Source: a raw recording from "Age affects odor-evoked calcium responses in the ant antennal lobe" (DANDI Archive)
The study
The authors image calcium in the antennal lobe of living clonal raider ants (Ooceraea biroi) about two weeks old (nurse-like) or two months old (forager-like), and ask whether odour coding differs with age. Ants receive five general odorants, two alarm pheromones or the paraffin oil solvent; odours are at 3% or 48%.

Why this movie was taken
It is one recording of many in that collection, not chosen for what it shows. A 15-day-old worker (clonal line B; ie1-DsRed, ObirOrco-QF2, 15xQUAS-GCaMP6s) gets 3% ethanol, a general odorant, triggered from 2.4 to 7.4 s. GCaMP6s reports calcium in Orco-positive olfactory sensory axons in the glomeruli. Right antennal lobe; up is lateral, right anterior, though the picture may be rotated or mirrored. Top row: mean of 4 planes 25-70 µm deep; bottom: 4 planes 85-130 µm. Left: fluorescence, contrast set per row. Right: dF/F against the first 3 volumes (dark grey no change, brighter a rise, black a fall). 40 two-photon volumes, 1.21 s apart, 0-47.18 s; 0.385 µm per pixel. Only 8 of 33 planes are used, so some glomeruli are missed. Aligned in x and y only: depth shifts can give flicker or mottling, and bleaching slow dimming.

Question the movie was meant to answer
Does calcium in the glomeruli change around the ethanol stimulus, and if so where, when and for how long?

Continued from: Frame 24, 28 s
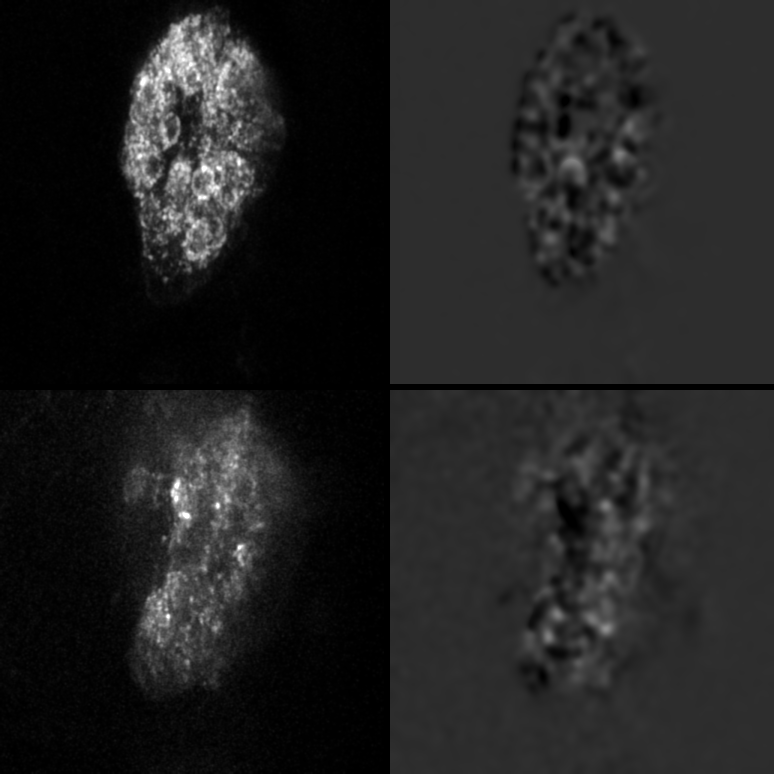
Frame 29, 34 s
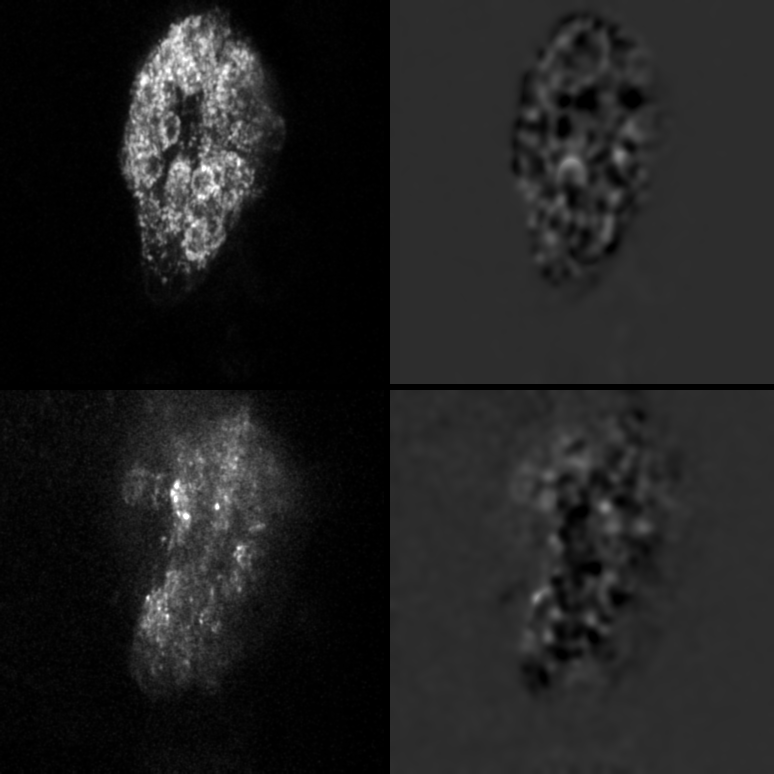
The sensory axons hold a mild rise along the deep flank for about 5 s, then lose it within one volume, 21 to 27 s after the trigger ended. The patch where the flank meets the sparsely labelled end fills out at 29 to 30 s and is weaker and broken up by 31 s, while the neighbouring flank still holds at 33 s. Spontaneous firing in those terminals could produce such a rise, but by 34 s the flank and much of the end are at or below baseline and their fine texture blurs, so depth movement again explains the loss better than calcium decay. Such falls have recurred at irregular intervals since 7 s, which suits intermittent muscle or haemolymph movement rather than ethanol.

The punctum beside the compact glomerulus survives this fall too, so it remains the best candidate for sustained activity or a lasting focus offset. In the shallow glomeruli, the bright cap persists and a bright spot near the far end fades after 30 s; at 34 s thin rings and larger dark spots beside the core suggest a shift there too.

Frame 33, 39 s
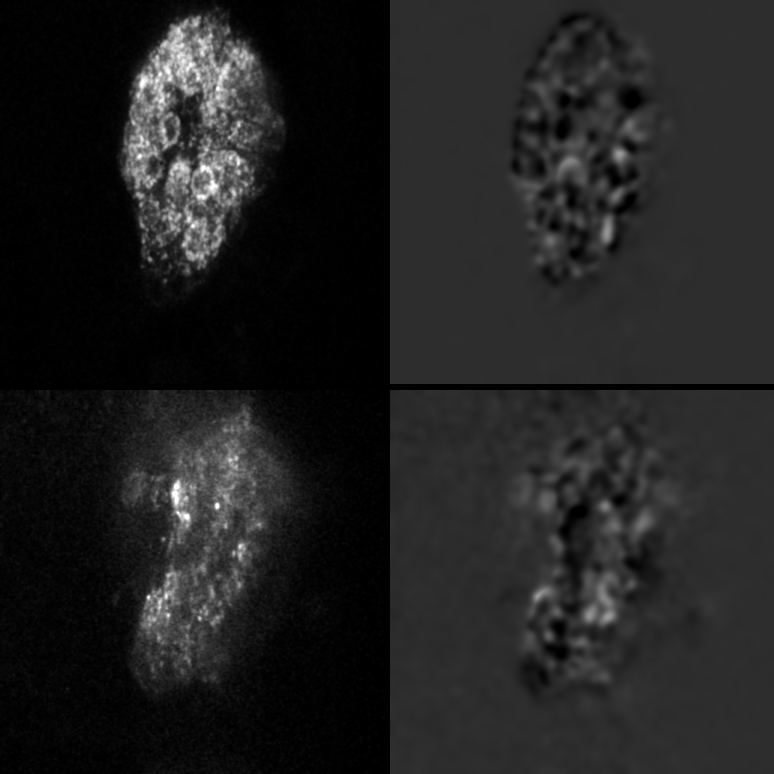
The sensory axons deep in the lobe go through another fall and recovery, 27 to 32 s after the trigger ended, with nothing tied to ethanol. Signal drops furthest across the sparsely labelled end and adjoining flank at 35 to 36 s, starts to return at 38 s, and by 39 s overshoots into a bright patch where flank and end meet, close to where one formed at 28 to 30 s. Local terminals there could fire in repeated spontaneous bursts, and the gradual rise is compatible with that.

However, the same axons sharpen from blur into bright puncta as the patch appears. At 39 s the shallow glomeruli near the far end also change, with a bright streak replacing part of their dark rim. Both depths shifting together suggests that the whole lobe moved, probably back towards an earlier position.

The punctum beside the compact glomerulus stays raised at much the same level through fall and recovery, so this swing does not separate steady firing from a lasting focus offset.

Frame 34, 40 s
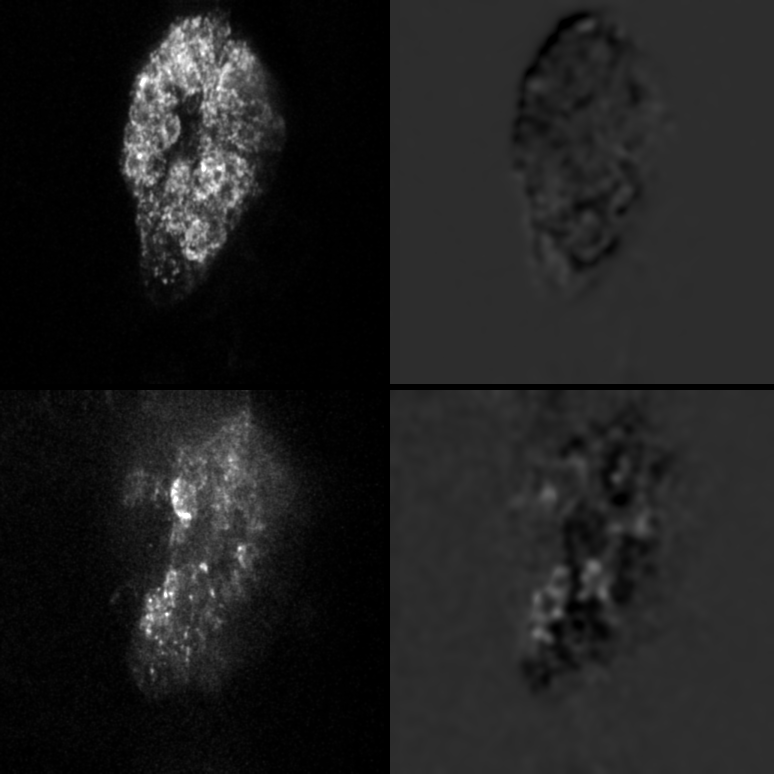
The shallow lobe moves back close to its baseline position about 33 s after the trigger ended, and the sensory axons still show no ethanol response. Most of the strong shallow mottling collapses within one volume to a nearly even level slightly below baseline. The bright cap and the dark spots beside the core, held for over 20 s, fade together, and several rings fill in. Decaying calcium could remove the cap, but not the neighbouring losses as well, so this strongly supports a lasting depth offset. A dark rim along one edge shows that the realignment is incomplete.

The deep lobe realigns only partly. The wedge beside the compact glomerulus weakens, but the patch where flank and end meet shrinks, much of the end falls below baseline, and a cluster of puncta along one side of the end brightens. Above that meeting point a varicosity, faint at 0 s, suddenly becomes one of the brightest points in the deep lobe; it may have fired or been brought into the section.

The punctum raised beside the compact glomerulus since 13 s disappears in this same volume. Losing it as the lobe nears the position of 0 s, when it was also missing, points to a focus offset rather than steady firing. A different, weaker spot on the glomerulus's outer side is raised instead.

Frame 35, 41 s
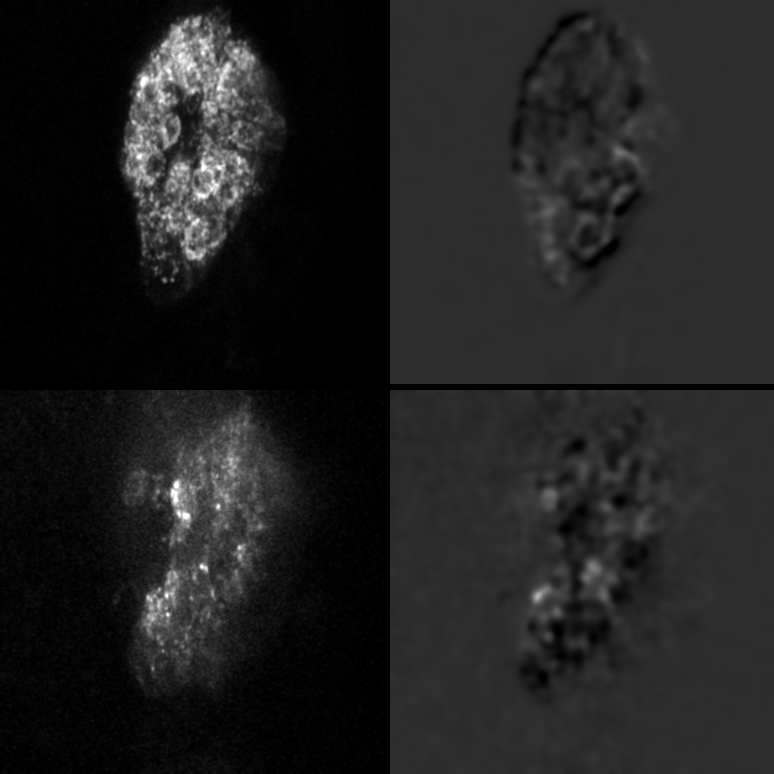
The lobe shifts again within one volume, so the return towards baseline at 40 s was only brief, and the sensory axons still show no ethanol response about 34 s after the trigger ended. Several shallow glomeruli become sharp rings. In the one nearest the far end, dF/F rises around the rim while its centre falls below baseline and a dark crescent lies just outside. Firing could raise calcium in the outer terminals, but it would not hollow the centre or darken the outer edge, so the section probably now cuts this glomerulus at another depth, through a terminal-rich rind. The sparse puncta on the side away from the crescent brighten together, as expected from a tilt.

Deep in the lobe, the filled part of the compact glomerulus shrinks slightly, and the raised cluster in the sparsely labelled end contracts to one corner. The bright varicosity above the junction of flank and end stays bright, which could be continued firing or focus. The punctum on the inner side of the compact glomerulus reappears as the lobe leaves its baseline position, again following focus, while the separate spot on its outer side stays raised.

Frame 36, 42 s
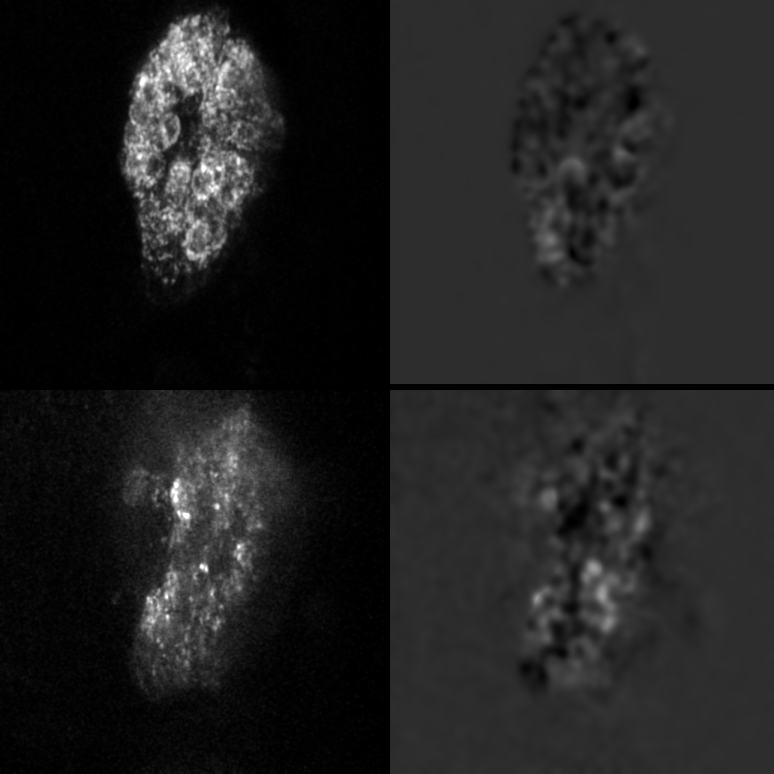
The lobe seems to have slipped partly back towards the offset position it held before 40 s, and the sensory axons still show no ethanol response about 35 s after the trigger ended. In the shallow planes, the bright cap near the dark core strengthens again with dark spots around the core, while the raised ring near the far end and much of its dark crescent disappear. A cap that leaves and returns together with neighbouring losses follows brain position better than firing in its outer terminals. A group of sparse puncta near the far end stays raised, now more strongly than the cap; local firing is possible, but the group came up with the shift at 41 s.

Deep in the lobe, the dark wedge along the compact glomerulus deepens again as signal returns across much of the sparsely labelled end. The strongest rise is a curved band of puncta where flank and end meet, running down from the varicosity that became bright at 40 s. Repeated spontaneous firing there remains possible, but this rise again coincides with a shift at both depths. The spot on the outer side of the compact glomerulus stays raised, and the inner punctum only weakly.

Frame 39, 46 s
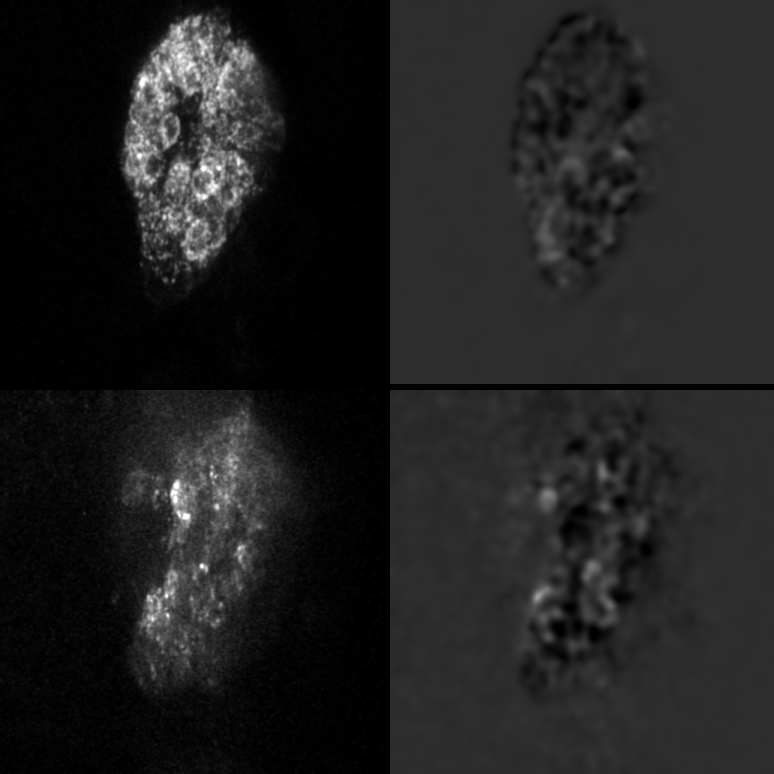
The sensory axons still show no ethanol response 36 to 39 s after the trigger ended, and the lobe keeps moving around its offset position. The curved band where the deep flank meets the sparsely labelled end lasts about four volumes, weakening at 44 s, filling out at 45 s and thinning to a narrow loop at 46 s. Spontaneous firing could sustain it, but the neighbouring flank rises and falls in step, and so does the bright varicosity at the head of the band, although it never dims to its level before 40 s. By 46 s, dark gaps deepen across the end and along the flank's edge, while a thin arc of puncta on the end's other side sharpens. This close pairing of gains and losses again suggests that axons are moving in and out of the section.

In the shallow planes, mottling softens at 45 s and strengthens at 46 s, while the bright cap remains, though weaker, and the group of puncta near the far end stays raised. The spot on the outer side of the compact glomerulus brightens slowly through these swings. Steady local calcium cannot be excluded, but slow drift bringing in that edge would look the same, and a rise this late cannot be tied to ethanol.

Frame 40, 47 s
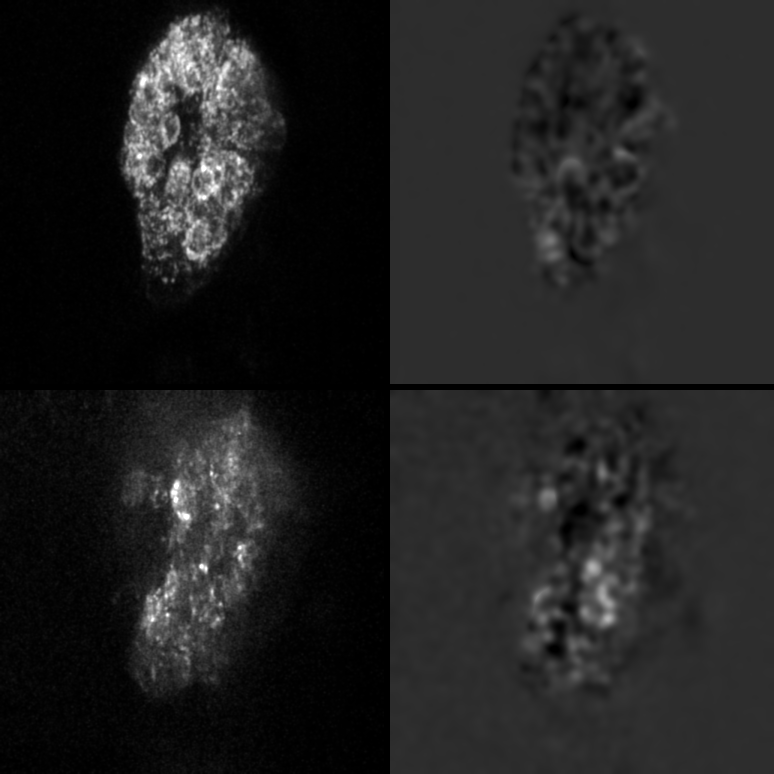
The recording ends with no glomerular ethanol response in the sensory axons, about 40 s after the trigger ended. Deep in the lobe, the loop where flank and end meet and the varicosity at its head brighten again within one volume, so the thinning at 46 s was not a final decay. Terminals there may fire in spontaneous bursts. However, the neighbouring flank rises too, the dark gaps across the end partly fill and the thin arc of puncta fades, so another small depth shift is likelier. The spot on the outer side of the compact glomerulus reaches its strongest level, its cause unresolved.

In the shallow planes, the bright cap holds at a modest level and the puncta near the far end stay raised, while a dark crescent lies along one edge of a nearby ringed glomerulus, again suggesting displacement.

Across the movie, no sampled glomerulus fills and holds a rise timed to ethanol. The nearest candidate is the broad shallow lateral patch, about 10% up from 6 to 8 s and back to baseline by about 23 s. A weak response spread over several glomeruli is possible, but so is movement. At 3%, ethanol may recruit few receptor types in these planes, and a response in an unsampled plane would be missed.

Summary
Olfactory receptor neurons send Orco-positive axons from the antenna into antennal lobe glomeruli. In insects generally, neurons sharing a receptor converge on one glomerulus, so an effective odour should raise presynaptic GCaMP6s signal throughout particular glomeruli for several seconds. Here the axons began at rest, and no sampled glomerulus did this during ethanol (2.4 to 7.4 s) or soon after. The only stimulus-timed rise that held was broad and weak: terminals at the probably lateral end of the shallow lobe rose about 10% from 6 to 8 s and sank to baseline by about 23 s.

Signal deep in the lobe repeatedly fell below baseline and recovered across many axons, at 1, 7–8, 16, 27, 34–38, 40–41, 44 and 46 s. Brain movement explains these best: gains and losses lay side by side, and axon texture blurred and sharpened with them. From 4 to 5 s one shallow glomerulus gained a bright cap beside dark spots, and this pattern strengthened for over 20 s. At 40 s the shallow lobe briefly resembled 0 s again, while the deep lobe realigned only partly. Part of the offset then returned. At the end, terminals where the deep flank meets the sparsely labelled end were raised, without any tie to ethanol.

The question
The movie answers only partly. I found no convincing glomerular response to 3% ethanol, so no responding glomerulus or duration can be given. The deep flank band at 5 to 6 s lay where later, odour-free swings recurred. The shallow lateral patch is a better candidate, because it stayed up at 7 s when the cap faded, but it outlines no glomerulus and a dark rim lay beside it. The method can show clearer responses: in another 15-day-old ant given 3% ethanol, a compact deep patch rose about 50% from 5 s and decayed over more than 10 s, and 48% 3-hexanone in an older ant raised several deep, glomerulus-sized patches from 7 to 10 s. This ant's other ethanol trial was spoiled by a larger shift at 6 to 7 s, so movement triggered by the stimulus is possible. Without a solvent trial I cannot separate that from odour, and weak or unsampled responses could be missed.

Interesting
1. The lateral patch could be a weak response across several receptor types. Low confidence; test with solvent trials and three-dimensional alignment using a calcium-insensitive label in the same axons.

2. Shallow glomeruli become bright-rimmed rings and fill at 40 s. Sensory axons may end mainly in an outer rind, as in honeybees. Moderate confidence; test with high-resolution stacks and a synaptic counterstain.

3. Small bright sites beside the compact deep glomerulus differ. The inner punctum was missing at 0 to 1 s, strongly raised from 13 to 39 s, lost at 40 s and weakly back at 41 s, so focus explains it well. The outer spot rose slowly from about 24 s to the end, and a varicosity near the junction of flank and end became bright at 40 s and stayed so. Spontaneous firing or drift could explain these two; track them through all 33 planes, with and without the antenna silenced.

